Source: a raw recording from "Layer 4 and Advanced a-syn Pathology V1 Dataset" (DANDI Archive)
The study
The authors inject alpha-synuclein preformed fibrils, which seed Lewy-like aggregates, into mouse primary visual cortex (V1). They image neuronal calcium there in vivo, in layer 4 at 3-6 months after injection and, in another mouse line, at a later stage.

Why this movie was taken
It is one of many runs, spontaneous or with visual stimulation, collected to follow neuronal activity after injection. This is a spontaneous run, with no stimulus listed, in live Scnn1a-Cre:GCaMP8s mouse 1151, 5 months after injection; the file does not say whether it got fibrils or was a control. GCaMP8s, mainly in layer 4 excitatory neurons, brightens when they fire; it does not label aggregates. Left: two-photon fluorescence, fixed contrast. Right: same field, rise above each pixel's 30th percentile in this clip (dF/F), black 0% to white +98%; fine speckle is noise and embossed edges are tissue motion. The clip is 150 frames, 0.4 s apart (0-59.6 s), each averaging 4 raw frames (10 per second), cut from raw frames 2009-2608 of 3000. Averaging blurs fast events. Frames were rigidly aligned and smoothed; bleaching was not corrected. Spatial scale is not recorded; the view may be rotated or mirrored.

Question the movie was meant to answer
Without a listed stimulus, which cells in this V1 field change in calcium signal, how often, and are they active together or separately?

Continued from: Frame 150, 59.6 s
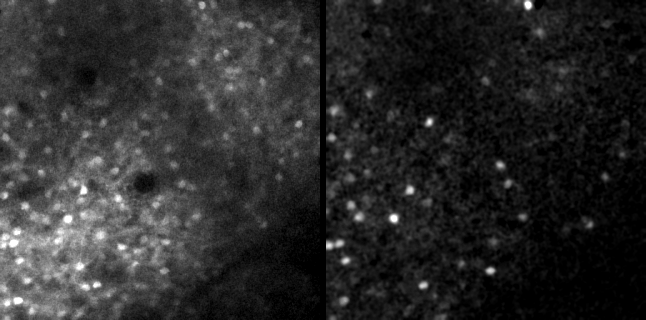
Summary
V1 excitatory neurons, mainly in layer 4, are driven by thalamic and local cortical input. Spiking admits calcium, so GCaMP8s brightens, then fades as calcium is cleared. Over this minute, scattered neurons were active in brief or sustained bouts, and membership turned over.

A scattered group active at 0 s faded by about 6 s. The row beside the dense region stayed raised near 11 s and dimmed by 14-16 s, and the field was quietest near 17-19 s. In the smaller patch, one neuron stayed high from about 23 to 32 s, while neighbours joined in staggered fashion at 26-28 s. Near 32 s a margin cell became very bright with visible processes. At least eight scattered cells rose together at 34-36 s; one dense-region soma among them stayed mostly high to the end, and its lower neighbour joined at 36.8 s with dendrite-like processes. Several dense-region cells started together at 48.4 s, and more were raised from 55 s to the end.

The tissue between cells brightened and dimmed by up to about 20% within seconds, in similar proportion across most of the field. Cell outlines did not change with it, except at 24.8-26.4 s, when the tissue was visibly distorted. Most of this haze is therefore probably neuropil activity, which is known to be spatially coherent in layer 2/3 of V1 [PMC5519560], rather than movement. A small axial shift or blood-volume change cannot be excluded.

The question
The movie answers this partly. It shows which cells change: row cells at 0 s, smaller-patch neurons at 26.8 s, two dense-region neighbours at 38.0 s and a wider dense-region set at 59.6 s. Some recur, including a row cell at 0 and 18-19 s, the neuron beside the round vessel at 7-11 and 40.4 s, and an isolated soma and distant margin cell that rose together near 34 s and again at 43.6 s. Event rates remain uncertain because averaging blurs spikes and one minute is short.

Activity is neither independent nor global. Neighbours often differ in timing, as at 26-28 s and 38-42 s. Yet starts cluster more than chance near 20 s, with the largest neuropil step, and at 48.4 s. No event recruits most somata. Higher spontaneous activity and synchrony have been reported in layer 2/3 of somatosensory cortex nine months after fibrils were injected into the striatum [PMC8643497], but treatment effects cannot be judged here.

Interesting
1. The scattered group that rises at 34-36 s is largely the same at 44-46 s, and partly the same from 49 s to the end; the cells raised at 0 s resemble the final set more weakly. This could be a recurring ensemble, perhaps linked to arousal, or slow axial drift. Tissue structure away from active cells drifts slowly but shows no clear return, which weakens the refocusing explanation. I am confident of the resemblance but less of its cause. Volumetric imaging with a static red marker, plus pupil and locomotion recording, would separate these.

2. Some neurons stay raised for many seconds, notably the smaller-patch cell from 23 to 32 s and a dense-region soma for most of 34 s to the end. They may be firing in trains, be unusually excitable or clear calcium slowly. Persistence is clear; mechanism is uncertain. Cell-attached recording during imaging would test it, and post hoc phospho-synuclein staining in animals of known treatment could show whether such cells carry aggregates.

3. Dendrite-like processes brighten with their soma from 36.8 s, are strongest at 37.2-37.6 s and fade from 38.0 s, while the soma stays very bright to 38.4 s. Dendritic calcium may rise and clear faster, but a lead of about one frame is only suggestive. I am fairly confident the signal is real. Faster multiplane imaging of soma and dendrites would decide.

